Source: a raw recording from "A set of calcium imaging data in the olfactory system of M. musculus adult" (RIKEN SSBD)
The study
In vivo two-photon GCaMP imaging at several levels of the adult mouse olfactory system, comparing activity during nasal airflow with activity during odors at several dilutions.

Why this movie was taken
It is one of many trials, labelled amyl acetate 1:2000 (inferred from 'aa2000'); the same series includes increased-airflow trials. It was not chosen for its content and may be uneventful. The tissue is inferred to be mitral/tufted cell dendrites in olfactory bulb glomeruli; the GCaMP variant is not recorded. Artificial sniffing, one cycle per 0.6 s, is inferred. Both panels show the same 489 x 24 µm strip. Top: gray fluorescence. Bottom: blurred dF/F against the mean of 36-41 s (black no change; red, yellow, white increasing; blue, cyan decreasing). Frames are 0.110 s apart, each the mean of 3 scans, covering 36.0-63.8 s of a 70 s recording. Stimulus times are not recorded; onset near 43 s is inferred from sampled trials of the series, and the offset is unknown. There is no motion or bleaching correction, so movement or focus shifts can also change the colours; detector offset is not subtracted.

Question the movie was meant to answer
Does fluorescence in this strip change around the odor period, where and when, and does it vary with the sniff cycle?

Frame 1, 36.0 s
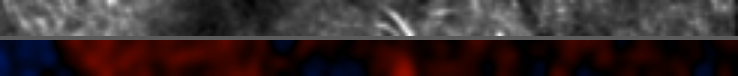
Mitral and tufted cells, the output neurons of the olfactory bulb, probably supply the GCaMP signal here through dendritic tufts packed into glomeruli. In mouse, each glomerulus collects axons from sensory neurons expressing one odorant receptor; their glutamate, together with local excitation among tufts, depolarizes the dendrites and lets calcium in, while periglomerular and short-axon cells restrain the response. Airflow alone can drive this circuit, because many sensory neurons also respond to mechanical pressure. The trial asks what dilute amyl acetate adds to rhythm-locked activity set by artificial sniffing, with odor inferred to arrive near 43 s.

The tissue is now in its pre-odor state. Finely mottled neuropil, consistent with tangled tufts, forms patches separated by a dim stretch that could be a gap between glomeruli or a vessel's shadow, and a few bright, curved processes run between patches, perhaps thicker dendrites. Resting brightness reflects indicator content as well as calcium, so brighter patches need not be more active. Fluorescence sits slightly above the baseline mean across part of one bright patch and the adjoining dim stretch, and slightly below it at that patch's outer end. This could be ongoing sniff-driven activity, but one frame cannot separate that from noise, which weighs most where tissue is dim, or from small movement, especially along the sharp processes.

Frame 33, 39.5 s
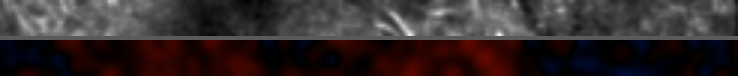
The glomerular tufts already follow the sniff before any odor. Calcium in the inner part of the first patch, the dim stretch and the central neuropil with its curved processes rises and falls nearly together every 0.60 s, by about 10–13% of baseline from trough to peak, with no sustained rise. Each inhalation probably excites pressure-sensitive sensory neurons, whose glutamate lets a little calcium into the tufts before it is cleared; in other work nasal airflow helps set the resting activity of glomeruli (PMC13116878). The tufts just beyond the dim stretch and those of the far patch follow far more weakly, and the outer end of the first patch only wanders, with small rises at 36.7 and 39.2 s. Such differences fit glomeruli whose receptors differ in their sensitivity to airflow.

The dim stretch keeps step with the inner first patch, so it may be the same glomerulus shaded by a vessel rather than a gap, although scattered light could also link them. Structures shift sideways by less than 0.1 µm within the cycle, and the fine processes of the outer end, which movement should disturb most, lack the rhythm. Breathing movement is therefore an unlikely main cause, though small axial focus changes cannot be ruled out. Because this interval is part of the baseline, values above the mean are balanced by lower ones and do not show net activation.

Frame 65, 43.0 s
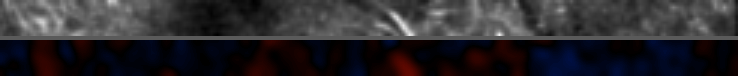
The tufts in the outer part of the first patch probably undergo a brief burst of calcium entry of their own just before the inferred odor onset. Fluorescence there sits near the mean through 41.9 s, jumps from 42.1 s to about 20% above it at 42.3 s, crests again at 42.6 s and has nearly gone by 43.0 s. The rise covers most of this outer part, strongest at one small spot, and brightens the raw signal without any visible shift of the processes. Lasting about 0.9 s, it outlives one sniff, and this part never follows the sniff rhythm, so spontaneous firing or a burst of local excitation among tufts fits better than an inhalation. A similar burst appears about three seconds before the stimulus in an increased-airflow trial of the same strip, so odor is not needed to produce it.

The inner first patch, dim stretch and central neuropil keep their 0.60 s rhythm through this burst: they are in a trough at 42.3 s while the outer part peaks, and their modest rises at 42.5 and 43.0 s, including along the curved process, are ordinary sniff peaks. That argues against a strip-wide illumination or focus change. The outer part therefore looks like a separate unit from its inner neighbour, and nothing sustained follows in either.

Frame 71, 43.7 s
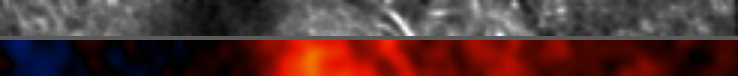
The mitral/tufted tufts just beyond the dim stretch have probably begun their odor response: fluorescence there is near or slightly below the mean through 43.5 s, climbs steeply to about 19% at 43.6 s and 33% at 43.7 s, and the neuropil brightens in the raw signal too. A rise this abrupt fits one inhalation delivering amyl acetate and many sensory axons releasing glutamate nearly together, with calcium entering the dendrites faster than it is cleared. These tufts barely followed the airflow rhythm before, so airflow at its earlier strength is an unlikely cause.

The rise is weaker across the curved processes and fainter in the far patch, while the first patch stays near or below the mean. This suggests glomeruli with different receptor input, though scattered or out-of-focus light could blur the boundaries. Structures keep their places, making movement an unlikely main cause.

The dip across the first patch and central neuropil at 43.4–43.5 s is the trough of the rhythm both already showed before the odor, with its usual timing and size, so it needs no new inhibition. The odor response rises with the next beat of that rhythm. Because the outer first patch is not recruited now, its burst at 42.3 s does not look like early odor.

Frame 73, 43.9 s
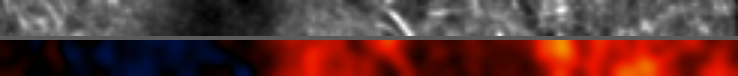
The far patch's tufts now join the response, about 0.2 s behind those beside the dim stretch. Fluorescence there climbs through 43.8 and 43.9 s, strongest at two spots whose neuropil also brightens in the raw signal, while the earlier-responding tufts peak at 43.7 s and begin to fall. The far patch's faint signal at 43.7 s was therefore a late start, not the weak input my last note suggested.

The lag is a fraction of one sniff, so both probably answer the same inhalation. Lower affinity for amyl acetate is unlikely to be the whole reason, because the far patch is about as late when extra airflow, without odor, drives the same strip in another trial. A fixed difference in timing fits better: sensory axons reached later by the air or slower to fire, early periglomerular inhibition, or a different mix of output cells, since mitral and tufted cells prefer different sniff phases (PMC7378796). The early decline beside the dim stretch fits glutamate input ending and calcium being cleared.

The neuropil between them fades, which argues against one wave spreading along the strip. Structures hold position, though a tilted focus shift remains possible. The first patch stays unrecruited, its slight dip no larger than its ordinary sniff rhythm.

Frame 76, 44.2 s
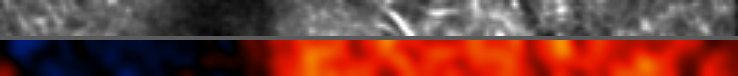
The tufts beside the dim stretch respond to a second inhalation. Their calcium signal falls to a trough at 44.0 s, turns up at 44.1 s and climbs steeply by 44.2 s to slightly more than the first peak, one sniff (0.6 s) later and in step with the rhythm that ran through the strip before the odor. Renewed glutamate release from sensory axons would reload the dendrites before they had fully cleared the first calcium load.

The central neuropil around the curved processes, only weakly engaged at first, drops to about 5% above baseline and then rises strongly to about 35%, brightening in the raw signal too. Odor building up in the nose, or stronger excitation among tufts, might recruit it now. The far patch stays high, sagging only slightly after 44.0 s; its later phase or slower decay could hide the rhythm.

The inner first patch dips at 44.0–44.1 s and then partly recovers, as it has on every sniff since before the odor. The trough is no deeper than its pre-odor ones, so it probably reflects airflow-driven input falling between inhalations and gives no evidence of lateral inhibition.

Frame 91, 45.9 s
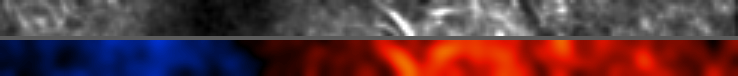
The glomerular tufts split into different time courses while all keep the sniff rhythm. Those beside the dim stretch crest at 44.3, 44.9 and 45.5 s, each time lower (about 36, 32 and 23% above baseline), and are in a trough near 9% at 45.9 s. The falling crests suggest that sensory axons are adapting, or that periglomerular cells are curbing their glutamate release.

The central neuropil instead builds over the same three inhalations, from about 39 to 45 to 48%, with clear troughs between. Calcium left from one sniff, odor accumulating in the nose or mutual excitation among tufts could add up this way. The bright curved process rises with it.

The far patch is strongest at 44.5–44.6 s, when the tufts beside the dim stretch are low, then weakens by 45.4 s and partly recovers at 45.7 s. This fits a lagging sniff phase better than one shared movement or illumination change, and its crests also decline.

The inner first patch and dim stretch keep swinging with the sniff, from a little above the mean down to about 10% below it in the inner patch at 45.9 s, close to their pre-odor range. The odor response of their neighbours has hardly changed them, so lateral inhibition is not needed to explain these dips.

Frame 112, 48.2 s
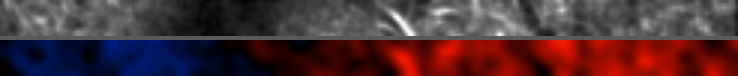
The glomerular tufts remain in a sustained, rhythmic response, with calcium probably topped up at each inhalation and partly cleared between. Those beside the dim stretch crest at 46.1, 46.7, 47.3 and 47.9 s, slipping from about 20 to 16% above baseline, with troughs of 6–9%. The central neuropil beats in step on a higher level, crests easing from about 45 to 34% and troughs from about 32 to 17%. The sniff-driven step stays about the same size while the level beneath it sinks, so the sustained part of the calcium load is fading faster than the response to each inhalation.

The far patch crests at 46.3, 47.0, 47.6 and 48.1 s, about 0.2–0.3 s after the central tufts, so the two nearly alternate. This supports a later sniff phase there, perhaps from slower sensory input or early inhibition, though rhythmic tilting of the focal plane could also create opposing signals.

The inner first patch and dim stretch beat with the central tufts, dipping at 47.1, 47.7 and 48.2 s and returning near baseline between. Their swing is the same as before the odor, which fits continuing airflow-driven input and argues against both bleaching and lateral inhibition as the cause of the dips.

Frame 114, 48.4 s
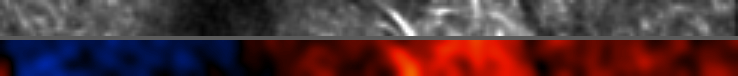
The central tufts around the curved processes probably receive a fresh burst of sensory glutamate, as one more inhalation reloads dendrites that never fully cleared their calcium. Their fluorescence climbs in two steps from about 17% above baseline at 48.2 s to 27% at 48.4 s, about seven sniffs after the steep rise at 44.2 s. The bright curved process stands highest and climbs too, holding its place, but it gains no more than the surrounding neuropil, as expected of a dendrite sharing this input rather than of a sharp structure moving.

The far patch weakens over the same 0.2 s, as expected if its later-phase input has ended and calcium is being cleared. The two responses part at the narrow dark gap, which suggests separate glomeruli and fits a smooth focal tilt less well, without excluding it.

The tufts beside the dim stretch gain little, so this inhalation drives them weakly. The inner first patch is in the trough of its own rhythm at 48.3 s and only starts to recover at 48.4 s, slightly behind the central rise. It stays below the mean here, but the timing still fits the shared sniff cycle.

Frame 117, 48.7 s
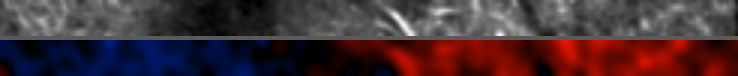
The central tufts now pass their peak and shed much of this sniff's calcium, while the far patch takes its turn. Fluorescence around the curved processes peaks at 48.5 s, then falls at 48.6 and 48.7 s without reaching baseline, as expected if sensory glutamate release has stopped and pumps and buffers are clearing calcium. The remainder could be what the next inhalation builds on.

The far patch strengthens from 48.5 s and stays high at 48.7 s, so it lags by about 0.1–0.2 s, similar to its delay at the first response. A repeated lag favours a stable timing difference between glomeruli, though breathing-locked focal tilt would also repeat.

The tufts beside the dim stretch rise only slightly at 48.5 s before fading almost to baseline, suggesting weak drive this sniff. The inner first patch returns to its mean at 48.5–48.6 s and falls again at 48.7 s, one more beat of its own rhythm, about the size it had before the odor. Airflow-driven input shared with the central tufts is the simplest link between them.

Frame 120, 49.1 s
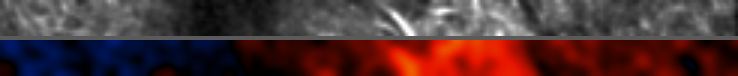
The central tufts probably answer the next inhalation, with new sensory glutamate adding calcium to what remained from the last one. Fluorescence around the curved processes turns up slightly at 48.9 s and climbs steeply through 49.0 and 49.1 s, about 0.6 s after the previous rise, as expected for one sniff. The surrounding neuropil rises with the sharp process while structures hold their places, which favours dendritic calcium over movement of that process alone.

The far patch holds until 48.9 s, then fades as the central tufts climb, so the alternation repeats. The change remains abrupt at the dark gap, supporting separate glomeruli with different sniff phases, although local focus shifts are not excluded.

The tufts beside the dim stretch recover only weakly, perhaps because their drive has adapted or is being inhibited. The first patch is lowest at 48.9 s and partly recovers as the central signal grows, so immediate inhibition by those tufts fits poorly. Its swing was as large before the odor, when the central tufts were not responding strongly, so airflow-locked input explains the dip better than delayed inhibition does.

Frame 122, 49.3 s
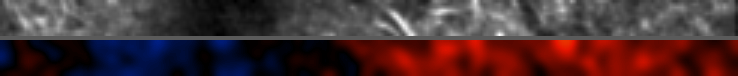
The central tufts now clear much of the calcium from this inhalation while the far patch takes its turn, repeating the handover seen one sniff (0.6 s) earlier. Fluorescence around the curved processes eases at 49.2 s and drops further by 49.3 s, still above baseline, as expected if sensory glutamate release has ended and clearance is incomplete. The far patch strengthens over the same two steps until the two are nearly equal, probably because its later input is arriving. A recurring lag supports a stable timing difference between glomeruli, but breathing-locked focal tilt would recur as well.

The tufts beside the dim stretch fall back to about baseline with little residue, so their drive is probably weaker or their calcium clears faster than in the central tufts. In the first patch, the outer end recovers at 49.3 s while the inner part and dim stretch dip on their usual sniff beat. The outer end has shown no steady sniff rhythm throughout, so the patch probably holds two separate units, and no single inhibitory signal need act on both.

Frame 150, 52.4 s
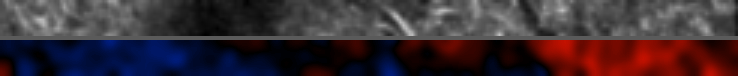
The central tufts lose much of their sustained calcium load while their response to each inhalation persists, and the far patch holds a steady plateau. Central sniff crests fall from about 26% above baseline at 49.6 s to 16–17% at 51.5 and 52.1 s, and the troughs from about 11% at 50.1 s to 3% at 52.4 s, when part of the curved process slips below its mean. Each sniff still adds roughly 10% or more. Sensory adaptation, growing inhibition or falling odor could drain the sustained part; focus drift or bleaching could contribute.

The far patch swings between about 8–10% and 16% with hardly any decline, crests at 50.5, 51.1, 51.7 and 52.4 s falling near the central troughs. Slow clearance would have faded by now, so its later-phase sensory input probably continues at nearly constant strength. That argues against a uniform loss of odor or of signal.

The tufts beside the dim stretch crest at about 11% at 50.3 s and return to baseline between sniffs, so they too are still driven, though weakly. The inner first patch and dim stretch keep swinging from about 5–10% below the mean to slightly above it, unchanged as the central signal falls, which makes ongoing inhibition by those tufts unconvincing.

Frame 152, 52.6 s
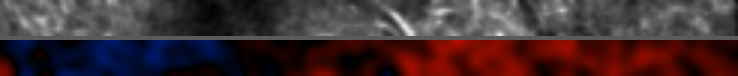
The central tufts still answer inhalation even though their sustained calcium load has shrunk: fresh sensory glutamate is probably refilling dendrites that had nearly emptied. Fluorescence around the curved processes rises slightly at 52.5 s and steeply by 52.6 s, from near baseline to clearly raised, and the neuropil brightens in the raw signal too. This is close to seven inferred sniffs after the rise at 48.4 s, so the rhythm has kept its phase. The low signal at 52.4 s was therefore partly a deeper trough, not simply a loss of drive; adaptation or faster clearance between sniffs could explain the lower floor.

The far patch fades modestly over the same 0.2 s, repeating the alternation, until the two sides are similar. The tufts beside the dim stretch gain only weakly by 52.6 s.

The first patch's inner part and the adjoining dim stretch dip most at 52.5 s, then partly recover as the central signal climbs. This again fits poorly with immediate inhibition by those tufts, though breathing-locked focus shifts remain possible.

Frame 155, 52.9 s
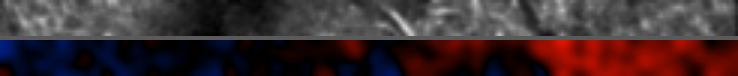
The central tufts now clear nearly all of this sniff's calcium while the far patch receives its later drive. Fluorescence around the curved processes peaks at 52.7 s, eases at 52.8 s and drops to patches at or just below baseline by 52.9 s. At 49.3 s the same phase left a clear residue, so the lower floor has now recurred; weaker sensory glutamate release or stronger inhibition could explain it. The far patch is lowest at 52.7 s, rises at 52.8 s and is strong by 52.9 s, at least 0.2 s behind, with the break still at the dark gap.

The first patch's inner part and dim stretch rise from below the mean to slightly above it at 52.7–52.8 s, then fall with the central tufts. This looks more like a shared airflow rhythm, or scattered light, than inhibition by those tufts. Opposite changes flanking the curved process hint at slight movement, so breathing-locked shifts may contribute.

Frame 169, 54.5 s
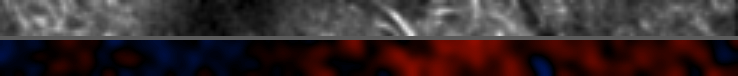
The far and central tufts both still follow inhalation on opposite beats, with only a modest loss of strength. The far patch crests at about 16–17% above baseline at 52.9 and 53.5 s and about 12% at 54.2 s, and its troughs sink from about 9% at 53.3 s to 5% at 54.5 s. Mild sensory adaptation, growing inhibition or slightly falling odor could reduce its glutamate drive, and bleaching or focus drift could contribute; sniff-to-sniff variation is almost as large.

The central tufts fall near baseline at 53.6 and 54.2 s but refill to about 14% at 53.3 s and 10% at 53.9 and 54.5 s. Inhalation therefore still triggers a calcium step there close to its earlier size, although almost none of the sustained load is left to carry it. The break between the two beats stays at the dark gap.

The inner first patch and dim stretch dip at 53.1, 53.7 and 54.3 s and come back to or just above the mean between, most clearly at 53.4 and 53.9 s, keeping the 0.6 s rhythm they had before the odor. The outer end stays low through 53.9 s without following it, then returns near the mean by 54.5 s. Airflow-locked input to the inner part is the likeliest cause, since movement should also have stirred the outer end's fine processes.

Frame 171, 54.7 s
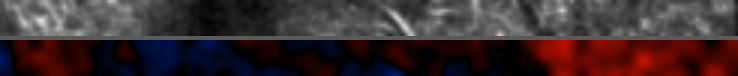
The far patch's tufts still receive strong, late-phase sensory input. Their calcium signal climbs slightly at 54.6 s and sharply by 54.7 s, two sniffs after the strong response at 53.5 s, and the neuropil beside the dark gap brightens in the raw signal. The crest recovers part of what the previous one lost, so the response varies from sniff to sniff.

The central tufts move the opposite way, easing at 54.6 s and falling to about baseline by 54.7 s, as expected if their glutamate input has ended and little calcium is left to clear. The switch remains abrupt at the dark gap, again favouring separate glomeruli over smooth focal tilt.

Most of the first patch's outer part rises a few percent above its mean at 54.6 s and stays there, while its inner part and the dim stretch turn down from their sniff peak. The outer part shows no regular sniff rhythm, so this is more likely a small spontaneous rise, like its burst at 42.3 s but much weaker, than an answer to this inhalation; a slight shift of its fine processes is also possible.

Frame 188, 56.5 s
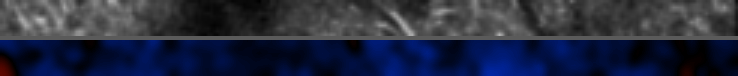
The far patch's tufts lose their odor response within about one sniff, probably because amyl acetate has left the nose and sensory glutamate release has fallen. Their calcium signal is strong at 55.3 s and still raised at 55.6 s. The late-phase peak due at about 55.9 s is missing, and by 56.2 s they lie about 6% below the pre-odor mean. Adaptation would probably fade more gradually, so I infer odor offset near 55.6–55.9 s.

The central tufts refill at 55.0 and 55.6 s, manage only a small rise at 56.2 s, then drop clearly below the mean at 56.5 s while the far patch returns partway toward it. The alternation therefore outlasts the large response, as airflow-driven input might, though breathing-locked movement could also do this.

The undershoot could reflect lingering inhibition or reduced airflow drive in adapted sensory neurons. The first patch and dim stretch are also low at 56.5 s, but only because they are in a sniff trough: they stood slightly above the mean at 56.3 s. The early undershoot is thus largely confined to the tufts that had responded, which bleaching or a shared focus drift would not predict.

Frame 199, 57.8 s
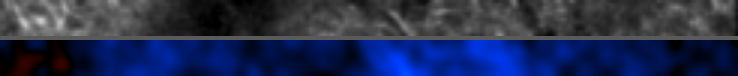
The central tufts sink further below their pre-odor level, probably because their resting calcium, normally sustained by airflow-driven input, is now suppressed. Their fluorescence goes from about 8% below the mean at 56.8 s to 15% at 57.3 s and 17% at 57.8 s, with refills of only 1–2% at 56.9 and 57.5 s. Those small bumps fall where sniff peaks are due, so inhalation still reaches these dendrites but adds little calcium. The drop is deepest where the odor response was sustained and largely stops at the dark gap, and it develops within about a second, so bleaching explains it poorly. Lingering periglomerular inhibition or adapted sensory axons releasing less glutamate could. The curved process also dims and loses contrast in the raw signal, so a local focus shift may add to it.

The far patch stays 6–9% low without its large late-phase peaks; slight crests at 57.1 and 57.7 s hint that its later beat persists in miniature.

The first patch's inner part and the dim stretch approach the mean at 57.0 and 57.5 s and dip at 57.3 and 57.8 s, keeping a much larger sniff rhythm than the central tufts. Airflow is therefore still entering the nose, and what has changed is local to the glomeruli that answered the odor.

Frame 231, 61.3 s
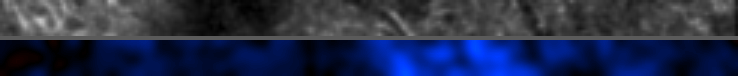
The central tufts settle into a sustained low-calcium state, probably because their resting, airflow-driven excitation remains reduced. Their fluorescence stays about 17–23% below the pre-odor mean from 57.8 to 61.3 s, deepest along the curved process and in the neuropil beside the dark gap, with no clear recovery. A sniff rhythm persists there, but its swing is only about a third of that before the odor. The state and the weakened rhythm together fit less glutamate arriving at each inhalation. Over five seconds after the inferred offset, this is long for fast periglomerular inhibition alone; adapted sensory axons, prolonged presynaptic inhibition or a lasting hyperpolarization of the dendrites would fit better. A similar though shallower undershoot follows extra airflow without odor in another trial of this strip, so it probably follows strong activation rather than amyl acetate itself. Continuing bleaching should deepen the deficit, which it does not.

The inner first patch and dim stretch keep beating every 0.6 s, with a swing about three-quarters or more of its pre-odor size, peaking near 58.8, 59.4, 59.9, 60.5 and 61.2 s on a slightly lowered level. A focus change around the central tufts could dim them, but it would not easily remove most of their rhythm while leaving the neighbours' intact. The far patch stays weakly low.

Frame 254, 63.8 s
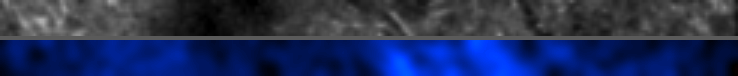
The central tufts stay in their low-calcium state to the end of the movie, about eight seconds after the inferred odor offset, neither recovering nor sinking further. Inhalation still refills these dendrites slightly, with sniff peaks about 17–18% and troughs about 22% below the pre-odor mean, but each step is only about a third of its pre-odor size. Their airflow-driven input is probably still reduced by sensory adaptation or prolonged presynaptic inhibition, although a small, lasting focus change around the curved process could add to the dimming. The far patch also stays weakly low, without its large late-phase peaks.

The inner first patch and dim stretch still beat with the sniff: they peak near 61.7, 62.3, 62.9 and 63.6 s and dip between, with most of their pre-odor swing, while the outer end shows no such rhythm. Their mean is now some 7–10% below the pre-odor level, which bleaching, focus drift or lowered resting activity could explain. Their steady rhythm makes them a useful internal check: airflow goes on exciting this glomerulus, so the weak beat of the central tufts is a local change. The clearest odor-period response, with its lagged sniff rhythm, therefore belongs to the tufts beyond the dim stretch.

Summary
Sensory axons release glutamate onto mitral/tufted dendrites in glomeruli, so calcium there reports odor- and airflow-driven input as shaped by local inhibition. Before 43 s the inner first patch, the dim stretch and the central tufts already rose and fell together every 0.60 s, by about 10–13%, probably driven by airflow; the outer first patch lacked this rhythm and showed a burst of its own (42.1–43.0 s). At 43.6–43.7 s the tufts beyond the dim stretch responded steeply, the far patch followed about 0.2 s later, and the central tufts around the curved processes were strongly recruited at 44.2 s. Each inhalation then reloaded the tufts. Those beside the dim stretch weakened from the third sniff on, the central tufts peaked near 45.5 s and declined steadily, and the far patch fell to a plateau by about 49 s that it largely held until odor offset, near 55.6–55.9 s. The first patch was not recruited and its inner part kept its own rhythm. The central tufts then sank about 20% below their pre-odor level from 57.8 to 63.8 s, with a sniff rhythm only a third of its earlier size.

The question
Yes, with limits. Fluorescence rises near the inferred odor onset (43.6–44.2 s) in all the tufts beyond the dim stretch, but not in the first patch, and the large response ends around 55.6–56.2 s. It varies with a 0.60 s cycle, matching the inferred sniff, before, during and after the odor. The odor raises the level and, beside the dim stretch and in the far patch, enlarges a weak rhythm; in the central tufts the step per sniff hardly changes (about 13%) while the level beneath it climbs and falls. In an increased-airflow trial of the same strip the inner first patch and dim stretch respond strongly, yet they ignore the odor, so the odor response is not simply extra airflow. Lateral movement within the cycle is below 0.1 µm, and the outer end lacks the rhythm, so movement is an unlikely main cause; axial focus changes are not excluded. Without recorded odor or sniff times I cannot assign true latency or phase, and one trial gives no measure of variability.

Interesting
1. The far tufts peak about 0.2–0.25 s after the central tufts, with an abrupt break at the dark gap. A similar lag appears before odor and in the airflow trial, so it is probably a fixed difference between glomeruli, set by sensory timing, inhibition or the mix of mitral and tufted cells, rather than affinity for amyl acetate alone. Confidence is moderate to high for the lag, low for its cause. Recording sniff phase and imaging sensory terminals would test this.

2. The central tufts stay low after the odor and lose most of their sniff rhythm, while the inner first patch keeps most of its own. Lasting presynaptic inhibition or adapted sensory axons could reduce airflow-driven input. A shallower undershoot follows airflow alone, so odor is not required. Confidence is moderate, because a local focus change could contribute to the dimming. Blank trials, longer recordings, imaging of sensory terminals and GABA-B blockade would help.

3. The inner first patch and the dim stretch behave as one airflow-sensitive unit, perhaps one glomerulus partly shaded by a vessel, that does not respond to this odor. Its dips during the odor are the troughs of a rhythm present beforehand, so they give no evidence of lateral inhibition. Confidence is moderate. Other odors and anatomical imaging of glomerular borders would test this.

